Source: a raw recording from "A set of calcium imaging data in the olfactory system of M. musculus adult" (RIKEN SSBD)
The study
In vivo two-photon GCaMP imaging of sensory neurons, their axon terminals in olfactory bulb glomeruli, and mitral/tufted (M/T) cells, comparing activity during nasal airflow and during odors at several dilutions.

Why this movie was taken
It is one of repeated trials at different airflow rates (files at 50, 100, 200 and 300 are listed); this is field anterior2, rate 300 (probably mL/min), trial 3. It films M/T cell dendrites in glomeruli of a living mouse; the GCaMP variant is not recorded. Both panels show the same 509 x 509 µm field, 1.99 µm per pixel. Left: gray fluorescence, fixed contrast, gamma 0.8, lightly smoothed. Right: dF/F against the mean of 0-9 s, 4 µm blur, detector offset not subtracted; black no change, red +30%, yellow +80%, white +150% or more, blue -25%, cyan -50%. 104 frames, 0.429 s apart, 3-frame running mean, 0.0 to 44.2 s of a 45 s recording. Airflow times are not recorded; onset near 13 s is only inferred from sampled trials of the series, and the end is unknown. No motion or bleaching correction. Sniffs are not resolved; fast flicker or banding may be aliasing.

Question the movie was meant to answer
Does fluorescence in M/T cell dendrites change during nasal airflow at this rate, and if so where, when and in which direction?

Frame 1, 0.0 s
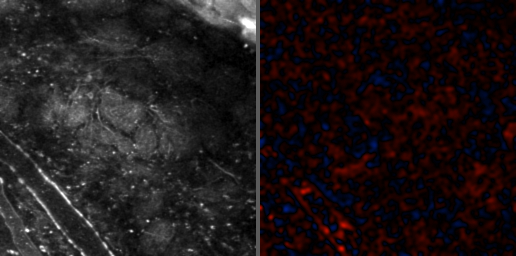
Mitral and tufted (M/T) cells, the output neurons of the olfactory bulb, each send an apical dendrite into a glomerulus, where its tuft receives glutamate from sensory axons that usually share one odorant receptor. GCaMP here reports calcium in those tufts: the central cluster of rounded, mottled territories is probably several neighbouring glomeruli, with thin processes, likely dendrites, running between and around them. A large vessel with a dark lumen and bright walls crosses the tissue nearby.

In other work, many sensory neurons respond to air pressure as well as odor, through cAMP signalling, so airflow alone can drive glomeruli. Periglomerular and short-axon cells can also inhibit M/T cells, so calcium might rise in some tufts and fall in others. The trial tests which happens at this strong flow.

For now the tufts appear to be at rest, before the inferred airflow onset. Their GCaMP signal is visible but modest, as expected from resting calcium and spontaneous, breathing-coupled input. The change map shows only weak, fine-grained rises and falls that fill no whole glomerulus; because this frame belongs to the baseline, near-zero change is expected. The strongest deviations follow the vessel walls, so they probably reflect slight tissue movement rather than neuronal calcium.

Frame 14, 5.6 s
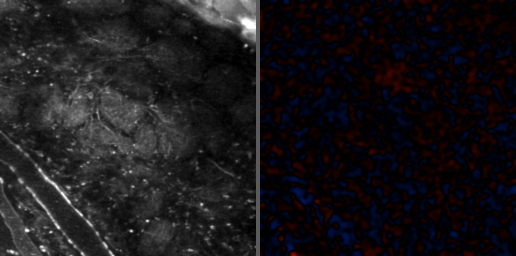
The M/T tufts stay near rest, with no sustained change in calcium before the inferred airflow onset. What stands out from the noise is weak and brief: the largest central glomerulus brightens slightly as a unit around 0.9 s, fades by 1.7 s and sits just below its mean by 2.6 s. At 5.6 s a different, dimmer territory just above it, probably another glomerulus, shows a similar faint rise.

Because each rise roughly fills one territory and its neighbours do not follow, tissue movement is a less likely cause than shared input. M/T cells of one glomerulus share sensory axons and are coupled by gap junctions, so their tufts tend to fluctuate together; spontaneous or breathing-driven glutamate release could do this, though these frames cannot resolve sniffs. The changes are small enough that some may be chance.

Along the vessel, the early rises give way to small falls, which supports the earlier reading of slight movement there. A real airflow response should be larger and outlast these fluctuations.

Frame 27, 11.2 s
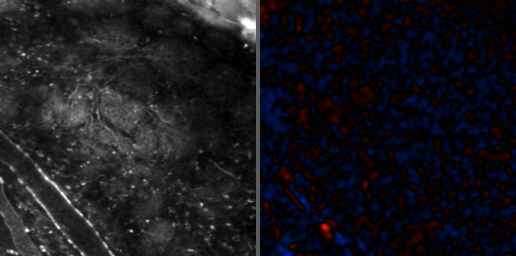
The M/T tufts are still at rest, but single glomeruli keep producing brief, separate calcium rises. The dim territory above the largest central glomerulus stays slightly raised at 6.4 s, then dips just below its mean by 7.3 s. At 8.6 s the glomeruli on the other side of the cluster brighten, over a faint, wider rise. By 9.4 s they fade and the small rounded glomerulus beside the largest one rises. It is still raised at 10.3 s, while the largest sits slightly below its mean, and is back near baseline at 11.2 s.

This turn-taking strengthens the earlier reading: each glomerulus probably receives its own bursts of glutamate, shared among its tufts. The dip next to an active glomerulus could reflect lateral inhibition, but is too weak to separate from noise. The three-frame averaging can also stretch a brief rise.

The strongest spot, at 11.2 s, lies at the vessel wall, so movement or something in the blood is likelier than neuronal calcium. No sustained airflow-like response has appeared.

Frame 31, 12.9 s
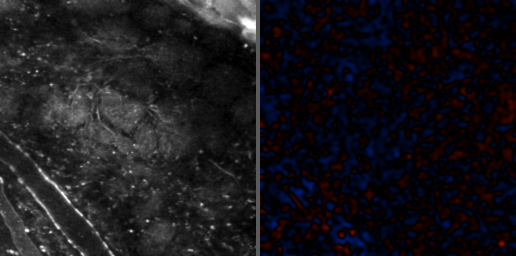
The M/T tufts show no clear airflow response yet, as the inferred onset near 13 s approaches. Faint calcium rises over parts of the largest central glomerulus and its bright neighbour at 11.2 s fade over the next second, and by 12.4 s this area sits slightly below its mean. These are still the size of the earlier resting fluctuations, so falling spontaneous input explains the dip as well as inhibition would.

From 12.0 s, a dim territory at the edge of the field, far from the cluster, probably another glomerulus, rises slightly, and by 12.4 s a patchy, faint rise covers the dim tissue between. This could be the start of a response, but a small focal shift or slow background change could look the same; dim tissue also exaggerates small changes.

The vessel-wall spot persists at 11.6 s and is almost gone by 12.9 s. Paired rise and fall stripes beside the wall persist, supporting a slight sideways tissue shift there.

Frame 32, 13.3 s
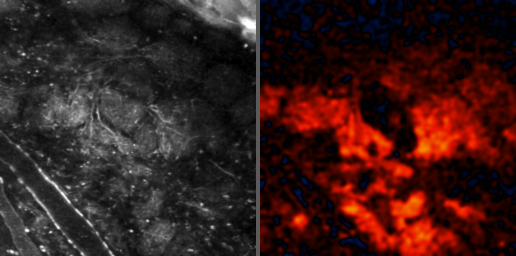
The M/T cells now switch on abruptly: within one frame, dendritic calcium jumps by about 20-40% in many glomeruli on both sides of the central cluster and in those nearer the vessel. Thin dendrites between glomeruli brighten too, so the M/T cells are probably firing, with action potentials spreading calcium through their apical dendrites. Because only one new raw frame enters each three-frame mean, the true jump may be nearly three times larger.

The largest glomerulus and the small rounded one beside it stay near baseline, with sharp edges against active neighbours. Both fluctuated earlier, so their tufts can probably report calcium; their sensory axons may respond weakly to flow, or local inhibition may cancel the input. No clear suppression appears.

The timing fits the inferred airflow onset, and many sensory inputs excited together would explain the breadth. Movement would not spare whole glomeruli so cleanly. The abruptness makes the earlier faint, patchy rise an unlikely start of this response.

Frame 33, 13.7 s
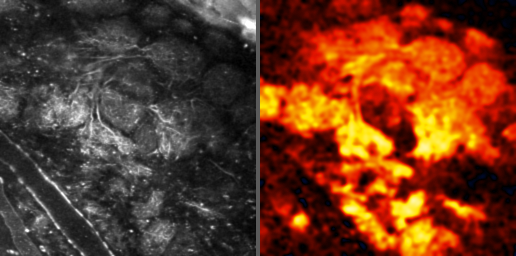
The M/T cell response now extends across most of the field. The tufts that switched on first more than double their rise, to about 65-85%, as expected if their calcium stays high while a second responding frame enters the running mean. The dim glomeruli on the side away from the vessel, nearly silent at 13.3 s, jump to about 40-55% together, so airflow probably excites sensory inputs to many glomeruli.

Their apparent delay is probably not biological: the size of the first step grew smoothly from one end of the scan to the other, as expected if airflow began partway through a frame, after those lines had been imaged. This also fits the long dendrites curving past the largest glomerulus, which were raised mainly near their active tufts and now brighten along their length, since action potentials spread in milliseconds.

The largest glomerulus now rises weakly and patchily, to about 20%, so its earlier quiet was partly a late or small response, perhaps with some signal from overlying dendrites. The small rounded one remains near baseline, through weak input or balancing inhibition; no clear suppression appears.

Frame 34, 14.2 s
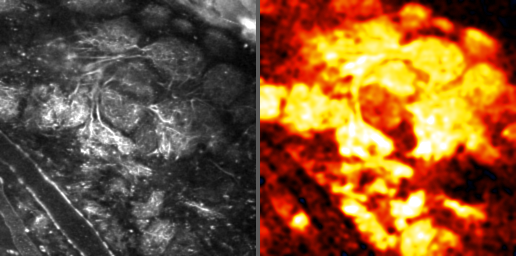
The M/T cells are now holding strongly raised calcium rather than firing one brief burst. The tufts that switched on first climb to about 100-150% above baseline, gaining a little less than in the previous step, as expected if their calcium rose at once, stayed high, and the running mean is now catching up. The dim glomeruli away from the vessel reach about 80-110%, still roughly one frame behind, which fits onset partway through a scan. The long dendrites brighten along their length with their tufts, so firing probably continues.

The largest glomerulus now rises as a whole, to about 30-50%, so its tufts probably do respond, only weakly. The small rounded one gains only a faint rise, which light from active neighbours could explain; weak sensory input or local inhibition remain possible reasons.

No territory falls below baseline. The vessel lumen and the bright non-neuronal tissue at the field's corner barely change, arguing against a general brightness shift.

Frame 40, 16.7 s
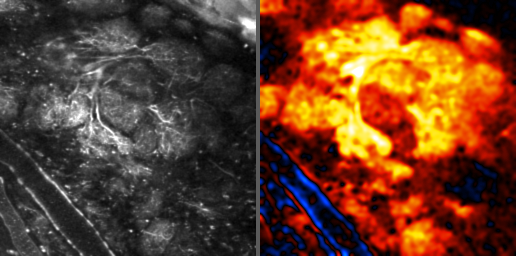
The M/T cells reach peak calcium at about 14.6-15.0 s, then partly relax. Most active tufts reach about 100-150%; by 16.7 s many are near 50-100%. Sensory adaptation or growing local inhibition could cause this, and the flow may also have changed. The decline is uneven: the tuft nearest the vessel and the thick dendrites feeding it stay high, so their cells probably keep firing, while the patchy tufts along the vessel fall early and steeply. The largest glomerulus peaks near 65%, then returns to about 30%. The small rounded one does respond, reaching about 45% at 15.4 s, slightly after its neighbours, before falling to 20%; some of that may be stray light.

The vessel probably dilates. From about 15 s, paired falls appear just inside both walls and strengthen, with thin rises outside them, and by 16.7 s both walls have moved outward, widening the vessel by about 3 µm. A sideways shift would not be this symmetric, and the delay of about two seconds fits neurovascular coupling known elsewhere. Vascular absorption or focal change could explain the dim patch now below baseline, and may exaggerate the tuft decline; inhibition remains possible.

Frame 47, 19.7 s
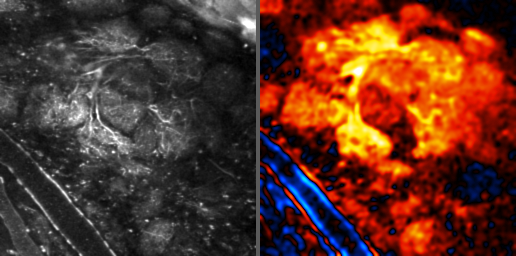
The M/T cells keep firing at a reduced level, and part of the population briefly recovers before slipping. Glomeruli away from the vessel hold until about 18.0 s and then decline, whereas the tuft nearest the vessel and the bright glomerulus across the thick dendrites from the largest one climb again until about 18.9 s, from roughly 79 to 91% and 55 to 67%, and only then fall. By 19.7 s most active glomeruli are at about 40-80%. Calcium usually clears faster than this once firing stops, so airflow probably continues while sensory neurons adapt or local inhibition grows. The passing recovery suggests that the drive also waxes and wanes. The vessel-side tuft and its thick dendrites stay among the most active, suggesting more persistent input or less inhibition there. The largest glomerulus remains weakly raised, and the small rounded one drops close to baseline.

The vessel's paired inner falls and outer rises strengthen until about 18 s, then level off with the vessel roughly 6 µm, or 12%, wider, supporting sustained dilation. The dim patch across the field stays below baseline and becomes more compact. Its lasting fall could be inhibition of a glomerulus, but absorption by more blood or a focal shift remains possible.

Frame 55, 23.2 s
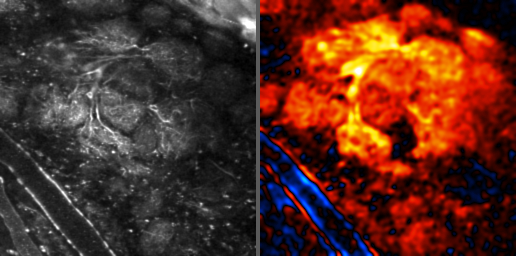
The M/T cells still hold calcium well above baseline ten seconds into the response, but their drive weakens in waves. Glomeruli away from the vessel recover slightly around 20.6-21.4 s; the vessel-side tuft recovers later, to about 83% at 21.9 s, three seconds after its previous crest, then falls to about 56%. The crest arrives progressively later along the direction of scanning, as expected if input pulsing at about 2 Hz is sampled too slowly, so breathing probably still paces the M/T cells during airflow. The apparent spread across the tissue need not be real. The isolated glomerulus beyond the vessel-side tuft drops to roughly 20%, while the thick dendrites and tufts at the far side of the cluster change less, so adaptation or inhibition probably differs between glomeruli.

The largest glomerulus stays weakly raised. The small rounded one settles at baseline, with specks just below it by 22.7 s; slight inhibition there is possible but unproven.

The vessel's inner falls narrow and weaken after about 21.5 s, and its extra width drops from nearly 6 to about 4 µm, so dilation is starting to ease. The dim patch below baseline also becomes weaker and more ragged, which fits a blood-volume or focal origin better than sustained inhibition of one glomerulus.

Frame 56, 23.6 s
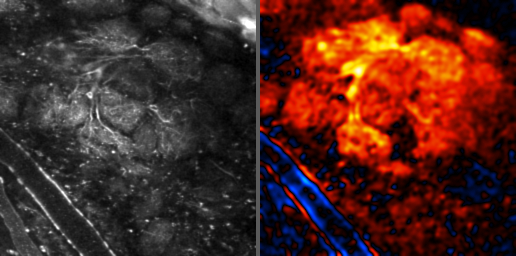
The M/T cells now lose calcium together. The vessel-side tufts were already declining by about 11 points per frame; within this frame the tuft nearest the vessel slips from about 56 to 42% above baseline, its neighbours on the far side of the small rounded glomerulus fall from about 45 to 31%, and the isolated glomerulus beyond the tuft is now only faintly raised. The raw drop may be larger, since only one new frame enters the running mean.

A shared fall about ten seconds after onset suggests that airflow has just stopped or weakened, removing sensory drive from many glomeruli at once, but the vessel-side fall could also be partly the trough of the slow waves seen earlier. The tufts away from the vessel fall less, the side that also lagged at onset, which fits a change partway through a scan. One step cannot exclude a brief dip.

The small rounded glomerulus stays at baseline. The vessel is still dilated, by roughly 4 µm, but has already lost about a third of its extra width, while the dim patch dips slightly further as nearby tissue fades.

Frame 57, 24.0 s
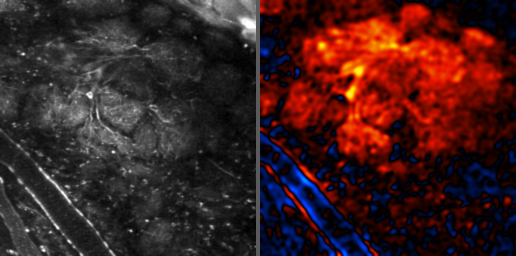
The M/T cells keep losing calcium across the field, so the drop at 23.6 s was not a one-frame dip; airflow has probably stopped or weakened. The tuft nearest the vessel falls to about 27% above baseline, its neighbours beyond the small rounded glomerulus to about 19%, and the isolated glomerulus returns to baseline. The tufts away from the vessel now fall clearly too, to about 30-45%, following their late onset and supporting a scan-timing lag.

The signal remains partly raised because the running mean still includes earlier activity, and because calcium extrusion and GCaMP unbinding take time. The paired dendrites feeding the vessel-side tuft dim with it, as expected if firing wanes, and the thick trunk above them drops from about 120 to 80%, in proportion to tufts on the same scan lines. A compact triangular body beside the paired dendrites does not follow: it holds near 85%. It is probably a cell body that keeps its calcium while dendrites lose theirs.

The largest glomerulus weakens slightly. The small rounded one stays near baseline, with scattered falls too small to show inhibition. The vessel stays about 3 µm wider than at rest, so dilation outlasts the neuronal decline.

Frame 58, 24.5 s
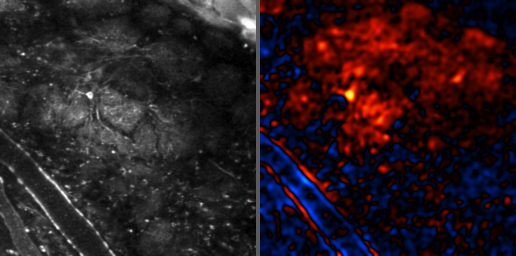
The M/T cells have now lost most of their airflow response: most tufts on both sides of the cluster fall to about 3-20% above baseline. This is the third large step, so the running mean should now contain mainly frames after the drop began; the remaining signal is probably residual calcium or weak firing. The paired dendrites return almost to baseline with their tuft, as expected once firing stops.

The largest glomerulus behaves differently, holding about 20-25% on average, so its weakening at 24.0 s did not continue. Release from inhibition by its neighbours could support it, but so could a spontaneous burst like those at rest.

The thick trunk drops to about 40%, like its tufts. The compact triangular body does the opposite and rises, from about 87 to 97%. It has a sharp outline and a thin process leading away from the largest glomerulus, so it is probably a soma, perhaps of a tufted or other juxtaglomerular cell, gaining calcium just as sensory drive ends. A crescent of fall beside it shows slight tissue shift, but that would not raise its mean. The vessel's paired changes persist, suggesting that dilation outlasts neuronal activity.

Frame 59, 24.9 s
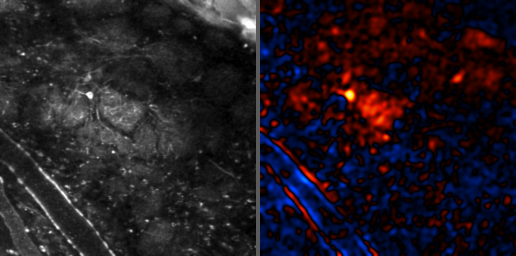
Most M/T cells have nearly finished clearing calcium, with tufts around the cluster now about 0-7% above baseline, so their firing has probably fallen close to rest. A glomerulus at the far edge of the field stays at roughly 17%, suggesting slower clearance or some remaining input.

The largest glomerulus now stands out because it holds about 23% on average while its neighbours go quiet. Its sharp outline makes stray light from active neighbours or overlying dendrites an unlikely source now; its own tufts probably still hold raised calcium. Release from lateral inhibition could sustain them, as could independent sensory input or a spontaneous burst.

The triangular soma climbs further, to about 105%, although the trunk above has faded to 13%, so its calcium is not simply that of the main dendrites. A second compact body nearby begins to rise as well, to about 25%. Both are probably cells that gain calcium as the main response ends, through rebound, lifted inhibition or slow signalling. Weak, scattered falls toward the vessel are too diffuse to show inhibition. The vessel remains about 3 µm wider than at rest, so dilation persists while easing.

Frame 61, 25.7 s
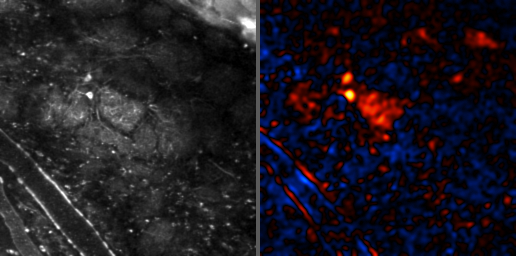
Most M/T cells finish clearing their airflow calcium. The dim glomeruli away from the vessel lose their last 5-10% rise by 25.7 s, and much of the field is now a few percent below baseline. Less spontaneous input or lingering inhibition could explain this, but the fall ignores glomerular borders, so blood volume, focus or bleaching is at least as likely.

The largest glomerulus barely changes over this second, holding a little over 20% with a sharp edge. Residual calcium should have faded further, so its tufts probably receive continuing input, perhaps helped by release from lateral inhibition. The bright glomerulus beside the two compact bodies keeps a weaker, patchy rise near 10%.

The upper compact body brightens from about 25 to 55%, while the nearby trunk falls to baseline and the lower soma peaks near 108%. The upper body is therefore a separate cell, gaining calcium after the dendrites have gone quiet. The lasting rise at the far edge fills a dim glomerulus at a steady 19%, so it is probably a second glomerulus with continuing input rather than tissue shift. The vessel has given up about two thirds of its extra width, so dilation is well into reversal.

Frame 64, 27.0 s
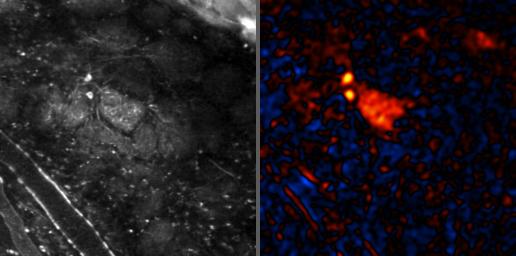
The tufts of the largest glomerulus raise their calcium again rather than slowly clearing it. After dipping to about 17% at 26.2 s, they average about 26-30% at 26.6-27.0 s and fill the glomerulus more evenly, while most neighbours stay near baseline. Renewed, shared input after the main response is therefore likely: its sensory axons may be delivering their own drive, or the tufts may be rebounding as inhibition lifts.

The two compact bodies beside it change in opposite directions. The upper climbs from about 55 to 83%, while the lower slips from about 102 to 76%, so a common shift or brightness change cannot explain both. Both are probably somata, perhaps of tufted or other juxtaglomerular cells, whose calcium peaks in turn after the main response.

The bright glomerulus on the other side of those somata fades further. The vessel's inner falls shorten and its outer rises thin, leaving it only about 1 µm wider than at rest, so dilation has nearly reversed within a few seconds of most neurons going quiet.

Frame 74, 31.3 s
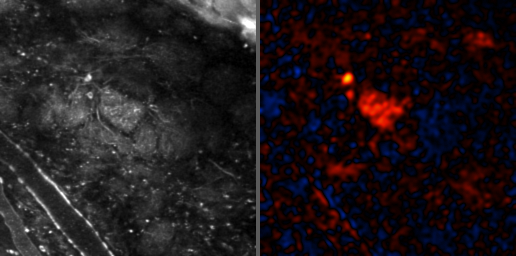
The tufts of the largest glomerulus keep their calcium high, mostly about 25-33% above baseline on average with brief dips, until 30.5 s, then ease slightly by 31.3 s. A plateau lasting some seven seconds after the main fall is too long for residual calcium, so ongoing sensory or local input is likely; a brief spontaneous burst now looks less plausible.

The two adjoining bodies hand over activity. The lower falls from about 76 to 30% by 29.2 s, while the upper climbs to about 100% at 28.7 s before dropping to near 62% by 30.5 s. As it dims, the lower body looks hollow, as it did at rest, as if its nucleus excludes GCaMP. Both are therefore probably somata, perhaps external tufted or other juxtaglomerular cells, with calcium rises several seconds long that peak at different times.

From about 30 s, weak rises of around 5% develop between the cluster and vessel and across the field, perhaps returning spontaneous input. A broad faint fall beside the largest glomerulus persists; inhibition is possible, but its diffuse borders also fit blood volume or focus.

The vessel is back at its resting width by about 28 s, then slightly narrower. Its wall nearer the cluster sits about 0.8 µm inward, but the field has also drifted by a similar amount, so constriction past rest is uncertain.

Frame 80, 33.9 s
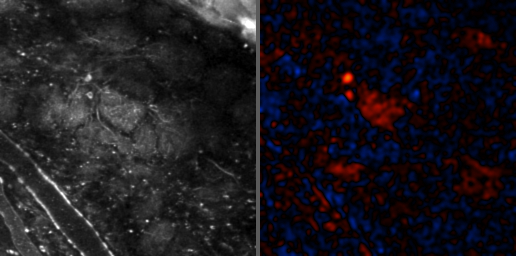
The tufts of the largest glomerulus now begin to lose their sustained drive. The slight easing at 31.3 s does not continue: they average about 25-30% above baseline until roughly 32.6 s, then fall as a unit to about 11% by 33.9 s. A step down after this long plateau suggests that ongoing input weakened, rather than that residual calcium was slowly clearing.

The upper soma first recovers, from about 62 to 72% by 32.2 s, then falls with the tufts to about 43%. It may therefore share some of this glomerulus's input, although its earlier peak and sag did not match the tufts' plateau. The lower soma changes little. Much of the surrounding tissue also slips faintly below baseline, but a shared brightness change could account for only part of the fall, because the weak patch between cluster and vessel persists. Those diffuse falls give no clear sign of inhibition.

The reversed stripes at the vessel wall look more broken, but the wall stays about 0.6-0.8 µm inward of its resting position, so slight narrowing or tissue shift continues.

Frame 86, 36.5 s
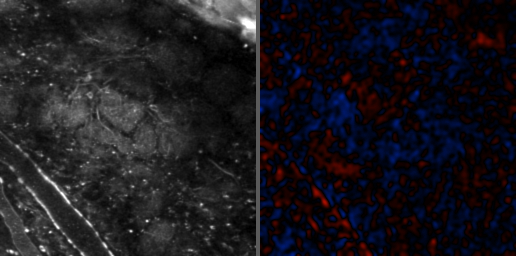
The tufts of the largest glomerulus now lose most of their remaining calcium, ending their long after-response. They first pause at about 10% above baseline until roughly 35.6 s, then fade almost to baseline by 36.5 s, so their extra input probably weakened in two steps rather than calcium simply clearing.

The two probable somata do not follow this pause. The upper falls from about 43% to 15% by 35.2 s and the lower to about 8% by 35.6 s, both ahead of the tufts, which weakens the suggestion that the upper one shares this glomerulus's input.

A weak patch near the far edge fades with the largest glomerulus, so a common drop in input or brightness may contribute. The bright glomerulus beside the somata slips a few percent below baseline from 34.8 s. Inhibition or reduced spontaneous input could do this, but the fall later spreads diffusely across neighbours.

The reversed stripes at the vessel wall persist, with the wall still slightly inward; slight constriction or tissue shift remains possible.

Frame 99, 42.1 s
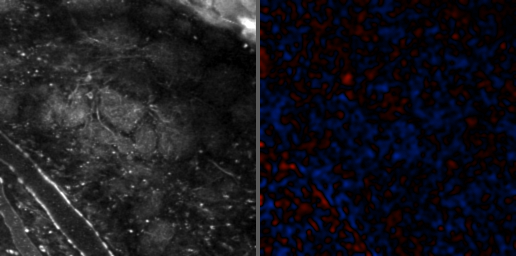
The M/T cells are back in a resting state, about 18 seconds after the main response ended. The largest glomerulus no longer sustains its drive, but its weak rise at 36.5 s fades by 37.3 s, returns at 38.2 s, disappears by 39.5 s and comes back faintly near 41.2 s. These partial rises resemble its fluctuations before airflow, so spontaneous or breathing-driven glutamate release has probably become its main input again, though some may be noise.

The bright glomerulus beside the somata largely recovers from its fall by about 38.6 s, which gives no support for lasting inhibition. The upper soma keeps a small, intermittent rise, perhaps occasional firing or slight focal change. Diffuse falls of only a few percent remain across glomerular borders, so bleaching, focus or blood volume explains them better than suppressed tufts.

The reversed stripes at the near vessel wall persist, strongest around 38.6 s. The whole field sits about 0.6 µm from where it began, so lasting tissue displacement contributes. But a pure shift should move both walls alike, and the far wall has hardly moved, so slight narrowing below resting width remains possible.

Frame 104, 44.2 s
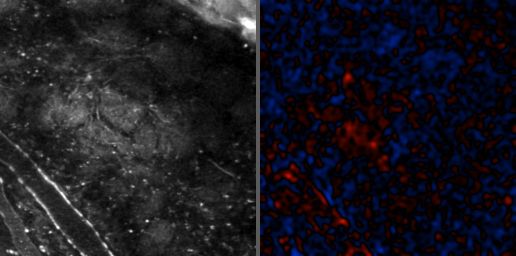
The M/T cells end the trial at rest, with small calcium rises again moving between glomeruli. The largest glomerulus shows only traces of change, about 2% or less. The vessel-side tuft, so strongly driven by airflow, then brightens patchily from 43.8 s and reaches about 5% on average and 10-15% in its brightest parts by 44.2 s, with a weaker rise in the bright glomerulus beside the somata. Spontaneous or breathing-driven glutamate release probably causes this, but the movie ends before its duration can be judged.

Because that tuft can still rise, and sat only diffusely below baseline beforehand, lasting inhibition there is unlikely. The upper soma stays raised throughout, creeping from about 13 to 18%; slow firing or a focal change could explain it. The near-wall stripes persist, through lasting tissue displacement, slight vessel narrowing or both.

Overall, this trial shows a broad calcium increase of about ten seconds, a sequence of after-responses in two somata and the largest glomerulus, and no convincing suppression; with airflow times unrecorded, the link to flow remains inferred.

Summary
Mitral/tufted (M/T) cells send dendritic tufts into glomeruli, where sensory axons excite them and local interneurons can restrain them. GCaMP reports their calcium. Until about 13 s, glomeruli showed only small, separate rises, probably spontaneous or breathing-driven. At 13.3 s many tufts switched on together, and by 13.7 s dendrites and dim outer glomeruli had joined, the lag fitting the line-by-line scan. Calcium peaked near 14.6-15.0 s, often 100-150% above baseline, then sagged unevenly, probably through sensory adaptation or growing inhibition, with crests about three seconds apart that probably alias a roughly 2 Hz breathing rhythm. From 23.6 s tufts lost calcium together, and most were near baseline by 24.9-25.7 s, as expected if sensory drive stopped. Two probable somata then peaked in turn, near 25 and 29 s. The largest glomerulus, weaker than its neighbours during the main response, held about 20-35% until about 32.6 s, then declined in two steps to near baseline by 36.5 s. The adjacent vessel probably dilated from about 15 s, by some 6 µm (12%) at 18-21 s, and regained resting width by about 28 s. Small resting fluctuations had returned by the end.

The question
Largely answered. M/T dendritic calcium clearly changes, and the direction is up: nearly all visible glomeruli and their connecting dendrites rise from 13.3 s (13.7 s shows the breadth), stay raised for about ten seconds, and fall together from 23.6 s. The small rounded glomerulus rises only briefly, to about 45%; the largest peaks near 65%, then outlasts the others. No glomerulus shows convincing suppression; diffuse falls of a few percent fit focus, blood volume or bleaching. Sharp glomerular borders, a drift below about 1 µm and return to baseline argue against movement as the main cause. Two other trials at this rate repeat the onset, the fall and the after-responses at nearly the same times. Single trials at 50 and 100 start and peak similarly but sag far sooner, which suggests that rate affects duration. Attribution to airflow remains inferred, because its times are unrecorded.

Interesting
1. The largest glomerulus keeps its calcium raised about nine seconds after its neighbours fall. Both other trials at this rate repeat this; it is weaker at 200 and nearly absent at 100 and 50. Release from lateral inhibition or separate sensory input could sustain it. The event is clear, the cause uncertain. Logged airflow, imaging of its sensory terminals, or local block of GABA receptors would separate the causes.

2. Two compact bodies beside that glomerulus gain calcium as the tufts go quiet: the lower peaks near 25 s, the upper climbs from about 10 to 100% by 28.7 s. Hollow centres and sharp outlines make them cells; their type is unknown, perhaps external tufted. The order repeats in both other trials at 300, and occurs earlier in a trial at 50, where the tufts fall earlier. Juxtaglomerular cells with OFF responses are known for odors (PMC3578271), but rebound or slow, non-neuronal signalling is possible. A z-stack, sparse labelling and varied airflow durations would test this.

3. The vessel's walls move apart about two seconds after neuronal onset and return after most firing ends, suggesting activity-driven dilation; it is also smaller in single trials at 100 and 50. Confidence is fairly high. Whether it then narrows below rest is uncertain, since the change is under about 1 µm and the tissue shifts by as much. Labelled plasma, fast line scans and glutamate receptor block would test this.

